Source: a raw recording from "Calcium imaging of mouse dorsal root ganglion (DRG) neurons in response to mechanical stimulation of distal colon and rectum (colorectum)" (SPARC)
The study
The authors image whole DRGs ex vivo, still connected to the distal colon and rectum, to characterise how colorectal sensory neurons respond to mechanical stimuli (distension, mucosal shear) and then to chemicals, and where those neurons lie.

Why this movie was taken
It is one of many recordings across ganglia, mice and stimuli, not chosen for what it shows. It films the L1 DRG of a male mouse, 8.8 weeks, saline group. VGLUT2 sensory neurons express GCaMP6f (brighter when calcium rises); widefield. The stimulus, read from the file name, is probably graded colorectal distension (steps from 15 to 60 mmHg); onset times are not recorded. Only a small share of a ganglion's neurons serve the colon. Top: fluorescence as deposited, reduced in size. Bottom: same field, aligned, each spot's rise over baseline relative to its surroundings (black none, white 7%), lightly smoothed; it hides field-wide changes, and focus shifts, movement, debris or dust can light it up. 175 frames, one in 20 of 3500, cover 0 to about 35 s (timed from this mouse's other recordings), so brief events can be missed. Scale not recorded.

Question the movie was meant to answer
Do any neurons in this ganglion change their calcium signal during the recording, and if so which, when and for how long?

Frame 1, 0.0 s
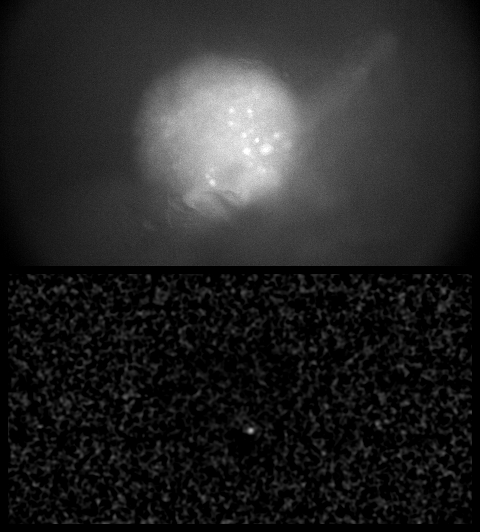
The system is a whole L1 dorsal root ganglion, a packed ball of sensory cell bodies that still sends axons through its nerve to the distal colon and rectum. A faint strand leaving the ganglion is probably nerve or root. When the gut wall stretches, mechanically gated channels in the afferent endings depolarise them, and spikes travel toward the spinal cord. Those that invade the soma open voltage-gated calcium channels, so GCaMP6f brightens there over tens to hundreds of milliseconds and fades more slowly. Distension, probably stepped from 15 to 60 mmHg, would test which neurons encode stretch; few here should serve the colon.

Most of the ganglion gives a diffuse GCaMP6f glow, blurred by out-of-focus cells. About a dozen somata stand out, mainly in the half nearest the strand. Steady brightness alone cannot separate activity from high expression, shallow depth or poor calcium control in damaged cells.

One soma-sized spot, beside the brightest cluster, already sits a few percent above its baseline, while the rest stays at noise level. That neuron may be spontaneously active or decaying from an earlier discharge. A single frame cannot tie it to distension, nor exclude slow bleaching or a focus shift.

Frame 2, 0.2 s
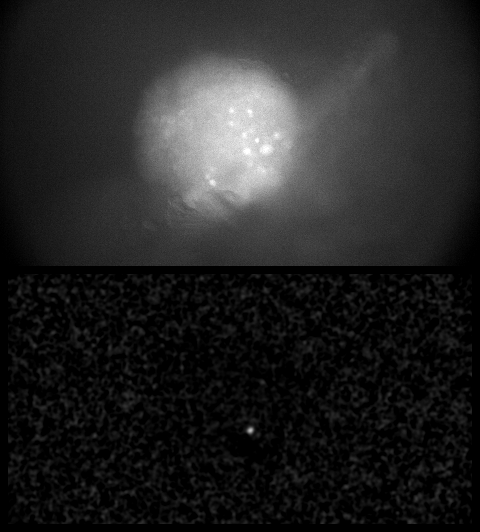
The same neuron beside the brightest cluster still holds its calcium signal a few percent above baseline, with no clear rise or fall over 0.2 s, while no other soma separates from the noise. Its return in the same soma-sized place makes a chance noise peak unlikely, though smoothing may link neighbouring frames.

In cortical neurons, GCaMP6f loses about half of a single-spike signal in this time. The steady level here therefore hints at continued firing, or at slow clearance by the pumps and mitochondria of a large DRG soma after an earlier burst. A resting cell bleaching slowly or lying in slightly different focus would look equally flat over so short a span. Only its later course can separate these, and nothing yet links the signal to distension.

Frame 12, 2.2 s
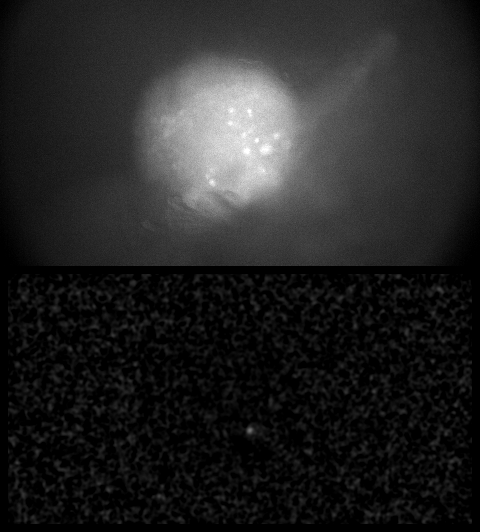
This neuron's calcium signal is slowly falling back. Its rise over baseline drops from about 5% to 3% in 2 s, mostly gradually, and stays in the same soma. Firing at a constant rate therefore looks unlikely over this longer span.

In the same kind of ganglion preparation, GCaMP6f separates single spikes at up to 4 per second (PMC6513768), so one spike's signal would be gone well within this time. The slower fall here probably means a large soma clearing calcium from an earlier discharge through membrane pumps, endoplasmic reticulum and mitochondria, or a cell whose firing is thinning out. Since the start of the rise was not filmed, its cause, including distension, stays unknown.

No other soma clearly rises above noise, so no group of neurons is being recruited. The ganglion shifts by less than a tenth of a soma width and the bright somata keep both their sharpness and their brightness relative to their surroundings, so drift or bleaching explains little of the fall.

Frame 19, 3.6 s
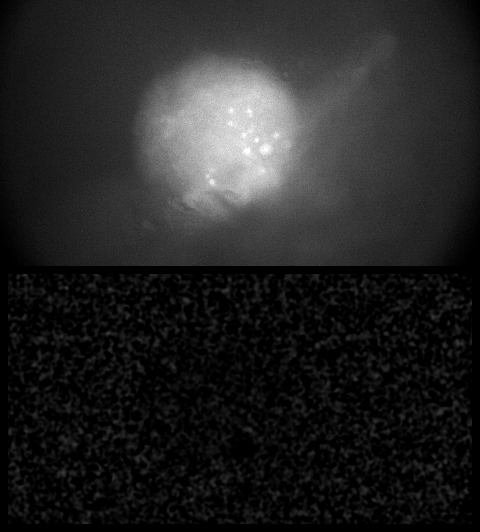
The neuron beside the brightest cluster loses almost all of its calcium rise. Its signal is under 2% by 2.8 s and only a trace at the edge of noise, a little over 1%, from 3.2 to 3.6 s. About half of the opening rise was gone by 2.4 s, and the elevated phase lasted roughly 3.5 s within the recording, plus any unseen time before it began.

If this was a discharge, the soma has probably stopped firing, or fires too little to offset calcium export and uptake into stores. With no renewed rise, sustained firing now looks unlikely.

Movement is a weak rival explanation. A soma-sized patch beside the spot lies below its own baseline, but it is a separate site, has been dark since 0.2 s and does not change as the spot fades, so the two are not the bright and dark halves of one shifting cell. The bright somata hold their brightness and position. No other soma becomes active, so there is still no sign of a distension-driven response.

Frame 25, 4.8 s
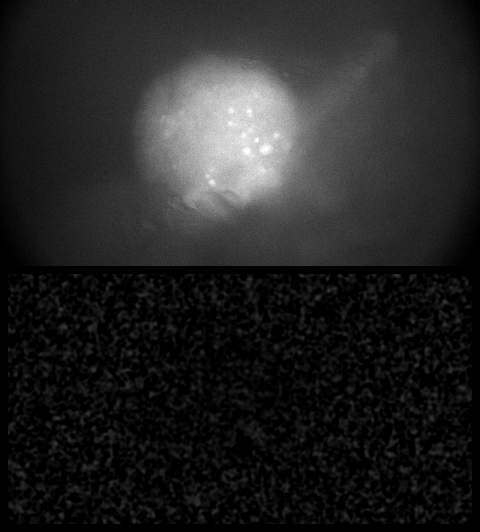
The ganglion is quiet over this interval: the neuron beside the brightest cluster sinks the last percent into noise with no renewed calcium rise, and no other soma separates from noise. With the signal at or near baseline for about a second, repeated bursts at short intervals look unlikely, although single spikes may be too small or brief to show at this sampling. If distension is under way, it is not visibly recruiting neurons here. Colonic afferents may be few, out of focus or below threshold, or the stimulus may not have begun.

The soma-sized below-baseline patch near the faded neuron is unchanged at 4.8 s. Its fluorescence has been steady since the start, so it is not a response to movement; it probably marks a neighbouring cell whose calcium is lower now than its average over the recording used as baseline. A faint haze beside the patch at the end stays within noise.

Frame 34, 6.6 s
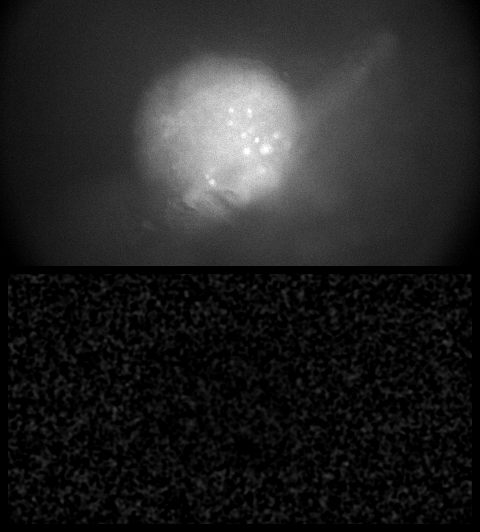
The ganglion stays almost silent from 4.8 to 6.6 s: no soma separates from noise in its rise over baseline, and the neuron beside the brightest cluster does not resume its calcium rise. That neuron has now been at or near noise for about 3 s, close to its recorded elevated phase, so tonic firing strong enough to hold up somatic calcium is unlikely. Rare single spikes could still escape this sampling, and out-of-focus glow dilutes the percentage change of any deeper cell.

The bright somata keep their glow without rising, which fits high GCaMP6f expression, shallow depth or steadily raised calcium rather than new discharge. The below-baseline patch near the earlier active spot persists, but the soma there has crept up by about 1% of its fluorescence since the start. That is close to noise, and could be the first calcium entry in a cell still below its average level. If colonic stretch has begun, it has not clearly recruited afferents here; without an onset time, this silence cannot be called non-responsiveness.

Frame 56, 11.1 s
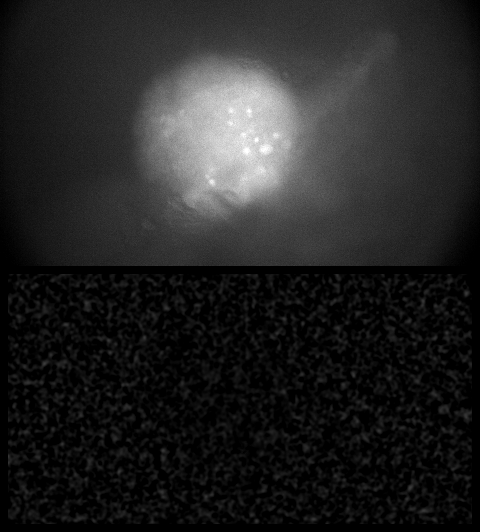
A neuron near the ganglion margin begins to load calcium between 6.6 and 11.1 s. It sits at the below-baseline patch near the spot that was active at the start: this soma's fluorescence, about 1% above its opening level at 6.6 s, climbs slowly to some 2% by 9 s and 5% by 11.1 s. The patch blends into the noise because the cell has only now reached its average level, so its rise does not yet show as a bright spot.

The climb takes seconds, far slower than a single spike. Repeated firing at a low but growing rate, with calcium entry slightly ahead of pumps and stores, would produce it; release from stores or a slow depolarisation could too. The ganglion moves by less than a tenth of a soma width and the bright somata hold their brightness, so movement or refocusing is unlikely.

No other soma rises, and the neuron beside the brightest cluster stays silent, its opening signal so far a single episode. The slow start could be an afferent meeting a gradual stretch, but no pressure timing ties it to distension.

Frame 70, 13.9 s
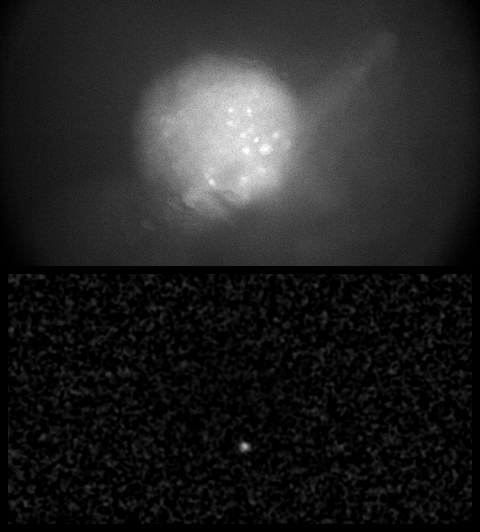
The neuron near the ganglion margin, several soma widths from the brightest cluster, loads calcium faster: its fluorescence goes from about 5% above its opening level at 11.1 s to about 11% by 13.9 s. In its rise over baseline it first shows faintly at about 12 s and reaches roughly 5% by 13.9 s, and the soma now stands out in the raw fluorescence too. It is a different cell from the one active at the start, some two to three soma widths away.

The climb continues a slow rise of several seconds and steepens here to between 1 and 2% per second. It probably reflects repeated and increasing firing, with each spike admitting calcium through voltage-gated channels faster than pumps and stores remove it; release from internal stores could add to it. Out-of-focus glow probably dilutes the true rise.

Movement is a weak explanation, because the rise is confined to one soma, is far larger than any drift could give, and is not shared by the other bright somata. A slowly adapting colonic afferent under increasing distension would fit, but so would spontaneous firing. With only one responder and no onset time, the cause remains open.

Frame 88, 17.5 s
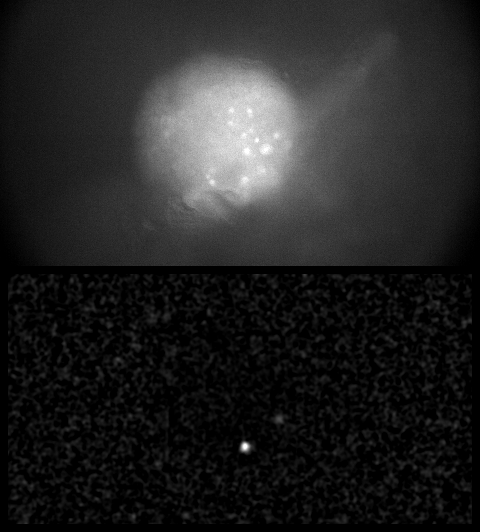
The neuron near the ganglion margin keeps loading calcium and then levels off. Its rise over baseline reaches the 7% display ceiling by about 15.3 s, but the raw fluorescence of the soma shows the course: about 11% above its opening level at 13.9 s, 13 to 14% at 15 s and close to 16% at 17.5 s, with the climb slowing sharply after 16 s. Calcium entry and clearance are therefore nearly in balance, after a rise spread over some 8 to 10 s. This probably means sustained firing that keeps entry matched to pumps and stores. A slowly adapting stretch afferent would behave this way, but so would ongoing spontaneous discharge.

A second site, on the far side of the brightest cluster from the marginal cell and nearer the strand, begins to rise: it is at noise at 16.9 s and about 2% at 17.1 to 17.5 s. Its broad, faint outline fits a deeper, out-of-focus soma. It lies several soma widths from the neuron active at the start, so it is a different cell. A later, second responder would fit recruitment at a higher threshold, but so short a rise could also be spontaneous.

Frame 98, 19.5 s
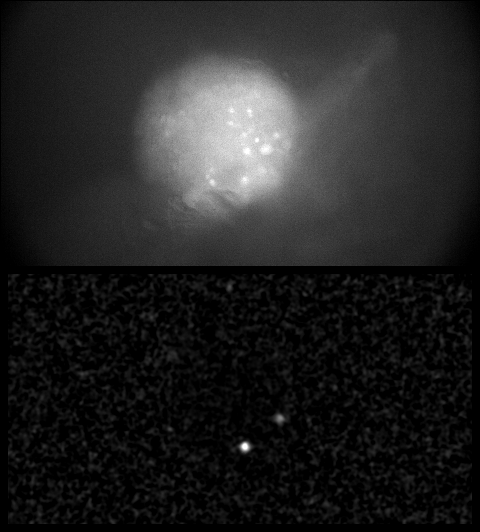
A second neuron, beside the brightest cluster on the side nearer the strand, is now loading calcium as well. Its signal grows from about 2% at 17.5 s to 3.5% by 18.9 s and holds near there to 19.5 s. The rise recurs in the same soma-sized place with no adjacent dip, and the bright somata beside it do not change, so a tissue shift is unlikely. Seconds of build-up probably mean repeated spikes, each adding calcium before the last is cleared. The soma is not distinct in raw fluorescence, so it may be deep and its true change diluted.

The neuron near the ganglion margin stays at the display ceiling, but its raw fluorescence still creeps up by under 1% of its level, so it shows no adaptation; it has been rising or raised for more than 10 s, which fits continued firing. Two overlapping responses, the second beginning some 8 to 10 s after the first, would suit afferents with different stretch thresholds; independent spontaneous discharge remains possible. No other soma clearly joins.

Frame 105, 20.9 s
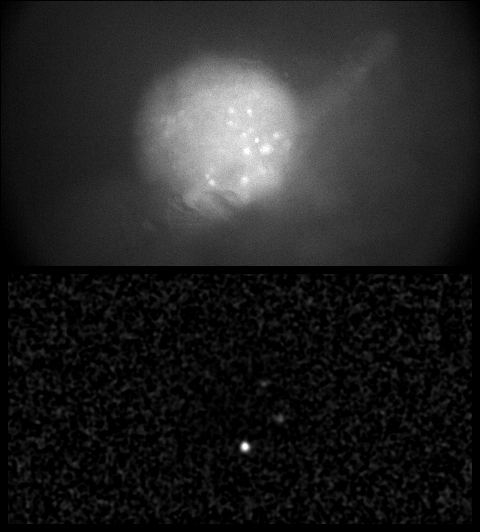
The second neuron, beside the brightest cluster, is already losing its calcium signal: it falls gradually from about 4% at 19.5 s to a little over 2% at 20.9 s. Calcium export and uptake into stores now probably outpace entry because firing has slowed or stopped. Rapid adaptation to a held stretch would fit, as would the end of a spontaneous burst. The bright somata beside it keep their brightness and sharpness, so refocusing is unlikely to explain the fall.

The neuron near the ganglion margin stays at the display ceiling and its raw fluorescence is flat, about 16% above its opening level, so it has reached a plateau and shows no decline more than 12 s after its rise began. The different courses argue against one shared movement and would suit a slowly and a more quickly adapting afferent.

A faint spot farther from the margin, between two groups of bright somata, appears only at 20.9 s at just under 2%; it is too weak and brief to count as a third responder yet.

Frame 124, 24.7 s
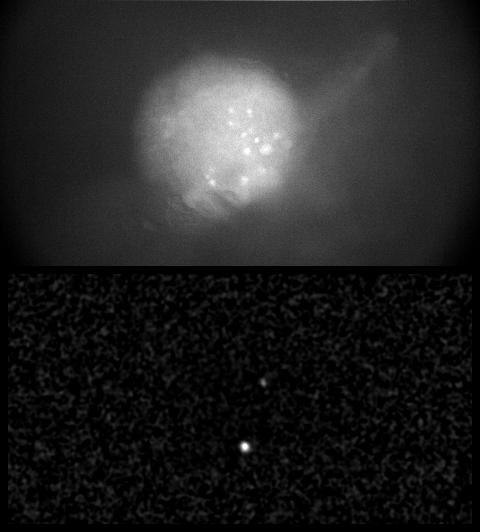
Two more neurons load calcium, so the faint spot at 20.9 s was the start of a real third response. That neuron, beside the small bright group farther from the marginal cell, climbs to 5 to 6% by 22.5 s, stays near 5% until about 24.3 s, then drops to about 3% by 24.7 s. A fourth neuron, still farther from the marginal cell, is faint at 21.9 s, peaks near 6% at 22.9 s, and is lost in noise by 24.7 s. Its brief signal probably reflects a short burst followed by calcium clearance, while the third cell probably fired for longer.

The second neuron is near noise by 22.1 s. The marginal neuron's raw fluorescence stays close to its plateau, more than 16 s after its rise began, so its firing probably continues.

Scattered somata with separate onsets and decays make shared movement unlikely. In a similar preparation each distension step was held for 5 s (PMC6513768), and the third response lasts about that long. Clustered recruitment after a quiet period would suit afferents with different thresholds and adaptation, although without an onset time coincident spontaneous firing remains possible.

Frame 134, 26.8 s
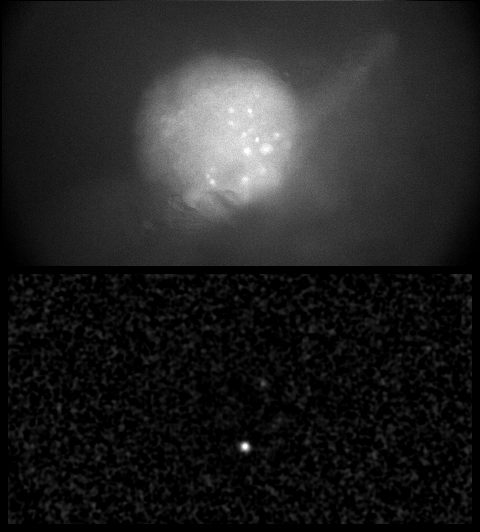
The third neuron, beside the small bright group farther from the marginal cell, finishes its main calcium recovery: its signal slides from about 3% at 24.7 s to the edge of noise by 25.7 s, so export and uptake into stores have probably overtaken entry as firing stopped or thinned. Its response lasted roughly 5 s.

A weaker signal returns in the same soma at 26.4 s and reaches a little over 2% at 26.6 to 26.8 s, clearly above noise. The bright somata keep their sharpness and brightness, so a focus change is unlikely, and a few renewed spikes are the simplest explanation. The dim haze beside the brightest cluster at 26.8 s stays at noise level; the ganglion jitters slightly in these frames, which could lift it.

The marginal neuron stays at the display ceiling, about 15% above its opening level in raw fluorescence and only slightly down from its plateau, more than 18 s after its rise began. This probably means continued firing. Its persistence while the other three fell back fits a slowly adapting afferent among faster-adapting ones, or independent spontaneous discharge.

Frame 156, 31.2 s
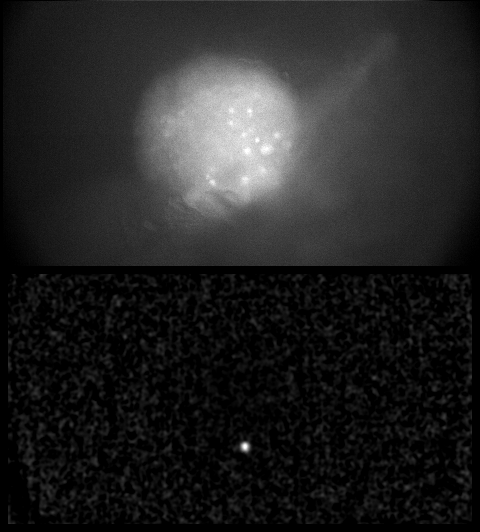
The neuron near the ganglion margin is the only cell with a strong calcium rise over this interval, and it stays at the display ceiling more than 22 s after its rise began. Its raw fluorescence shows a slow decline, though: by 31.2 s it has given back about a tenth of its peak rise. Sustained firing that is slowly thinning, with calcium entry a little behind export and uptake into stores, would explain this, although impaired clearance in a stressed soma could also hold calcium high, and slight bleaching could add to the fall. The other bright somata do not get crisper, so a focus change is not needed.

The third neuron's brief return, about 2% at 26.8 s, is gone by 27.6 s, which suits a few spikes. The haze beside the brightest cluster disappears too. The fourth neuron may brighten by about 1% between 27.4 and 28.4 s, but this is barely above noise.

No further neuron is recruited in over 4 s. If distension continues, only this slowly adapting candidate still signals it visibly; without pressure timing, spontaneous discharge remains possible.

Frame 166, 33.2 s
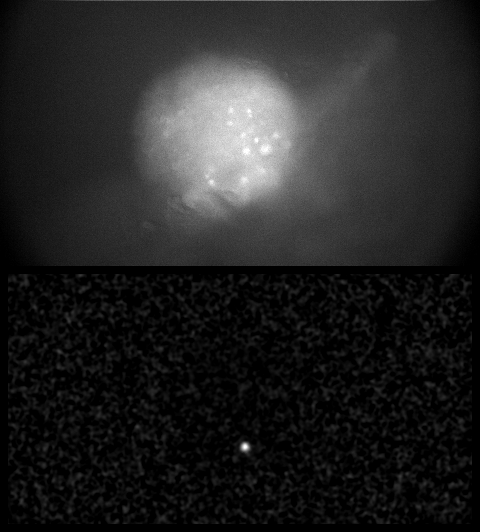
The marginal neuron keeps its calcium high through 33.2 s, more than 24 s after its rise began, and remains the only cell with a visible rise. The centre of the soma stays at the display ceiling, but its raw fluorescence has kept sliding and is now about 14% below its peak rise, so recovery has begun, very slowly. Calcium entry through repeated spiking probably still nearly balances export and uptake into stores, perhaps as firing adapts; slow clearance in a stressed soma, or slight bleaching, would look similar.

The ganglion shifts by about a tenth of a soma width by 33.2 s, yet the signal stays in the same soma with no matching dip beside it, so movement does not explain it. The other three neurons that responded after 17 s stay at noise, with no renewed burst. If stretch is being held, this cell behaves like a slowly adapting afferent; without pressure timing, ongoing spontaneous discharge fits equally well.

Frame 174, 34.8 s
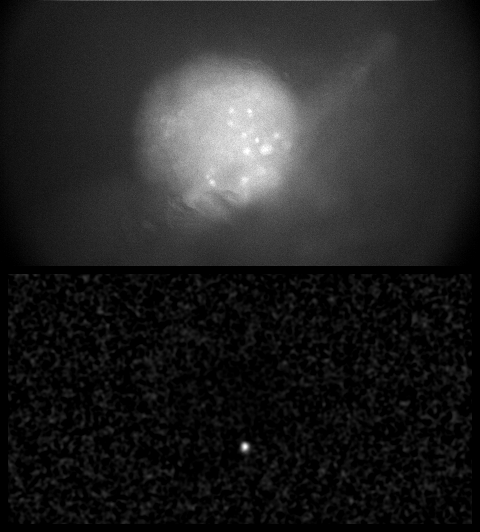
The marginal neuron holds its calcium high to the last sampled frames, more than 25 s after its rise began, and no other soma rises above noise. Its centre stays at or near the display ceiling. In raw fluorescence it is about 14% above its opening level, against a peak of about 16%, so it has recovered only about a seventh of its rise in 13 s. Continued spiking with calcium entry almost matching clearance remains the likeliest explanation; slow clearance in a stressed soma is the main alternative. The recording stops before the calcium falls far, so the full duration is unknown.

Across the movie, this neuron gave the only long-lasting response, while three others gave transients of about 2.5 to 5 s between roughly 17 and 26 s. The opening signal was a separate episode in a fifth soma, whose decay alone was filmed. These differing courses would suit stretch afferents with different thresholds and adaptation, but without pressure timing the movie cannot separate distension from spontaneous discharge.

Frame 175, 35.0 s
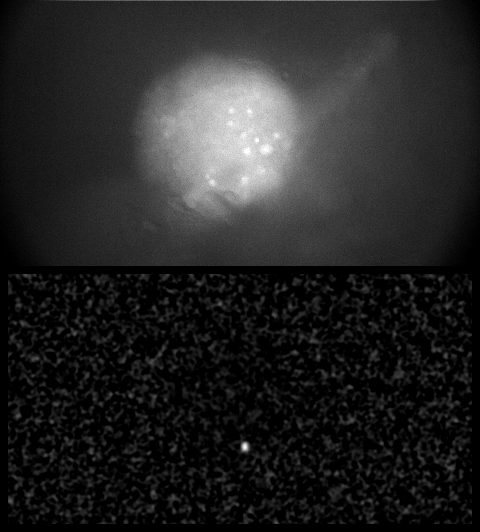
The ganglion does not visibly change over these last 0.2 s. The neuron near the margin still holds its calcium at or near the display ceiling, more than 25 s after its rise began, and no other soma is recruited. Calcium entry through continued spiking probably still nearly balances export and uptake into stores, but slow clearance in a stressed soma remains possible.

The soma's signal looks slightly narrower and more elongated than at 34.8 s. Background flicker rises across the whole field in the same frame, probably because the smoothing has fewer neighbouring frames at the end of the movie, so this one-frame change is not a sign of recovery or adaptation. In cortical neurons, GCaMP6f needs a few tenths of a second to lose much of its signal, so a pause in firing just before the end could go unseen. Whether this neuron would have stopped when a stretch was released remains untested here.

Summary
Stretch of the colon wall should depolarise afferent endings in the gut. Spikes reaching the DRG soma admit calcium, which GCaMP6f reports until pumps and stores clear it. One soma was already about 5% above baseline at 0 s and faded to noise by about 4 s, most likely the end of a discharge, since the bright somata nearby stay steady and the ganglion barely moves. No other soma responded until a neuron near the margin began to brighten slowly. It was about 2% above its opening level by 8 to 9 s, 5% by 11 s and 15 to 16% by 17 s, then held a plateau and lost only about a seventh of its rise by 35 s, probably through repeated firing. Until about 11 s it appears as a patch below baseline, because its baseline includes the later bright phase. A second neuron rose from about 17 s and faded by 22 s, a third was active from about 21 to 25.7 s with a brief weak return near 26.7 s, and a fourth for about 2.5 s around 22.9 s. Only the marginal neuron was clearly active after about 28 s. The separate time courses argue against shared movement.

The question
Yes, and the movie answers this partly. The marginal neuron is clear: at its resting level at 4.8 s, strong at 17.5, 26.8 and 35.0 s, and visible in raw fluorescence too, so raised for more than 25 s with no end seen. Three weaker neurons responded for roughly 5, 5 and 2.5 s, peaking near 4, 6 and 6%; the second is just starting at 17.5 s, while the others peak near 22.5 to 23 s. A fifth, at 0.0 s, shows only its decay. The third's return at 26.8 s is small but above noise; a possible return of the fourth near 28 s is not secure. Brief or deep responses could be missed. Without pressure timing, no response can be assigned to distension.

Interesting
1. The marginal neuron was inconspicuous at rest, rose over about 9 s, then stayed high to the end with only a slow decline. This could be slowly adapting firing or poor calcium clearance. The persistence is certain, the cause is not. In a similar preparation each distension step lasted 5 s (PMC6513768), so one such step would be too short to explain it. Recording its axon or spikes during timed stretch and release, then measuring calcium recovery, would separate them.

2. The somata brightest from the start gave no clear transients, whereas the marginal responder began dim. Bright cells may be non-colonic, highly expressing or stressed with raised resting calcium. I am moderately sure they were unresponsive, less so for brief events. High potassium, a viability dye and colonic retrograde tracing would test this.

3. Three scattered neurons began within about 5 s, some 8 to 10 s after the marginal cell started to rise. The third also gave a transient of about 5 s in a mucosal-shear recording of the same field, so it may answer both stimuli, as muscular-mucosal afferents do (PMC6513768), or fire spontaneously. Coupling through satellite glia is less likely, since dye coupling was absent in 3-month-old mice (PMC9916822) and this mouse is younger. A shared stimulus with different thresholds, or coincidence, remains; with one episode, confidence is low. Repeating timed distensions would show whether the order recurs.

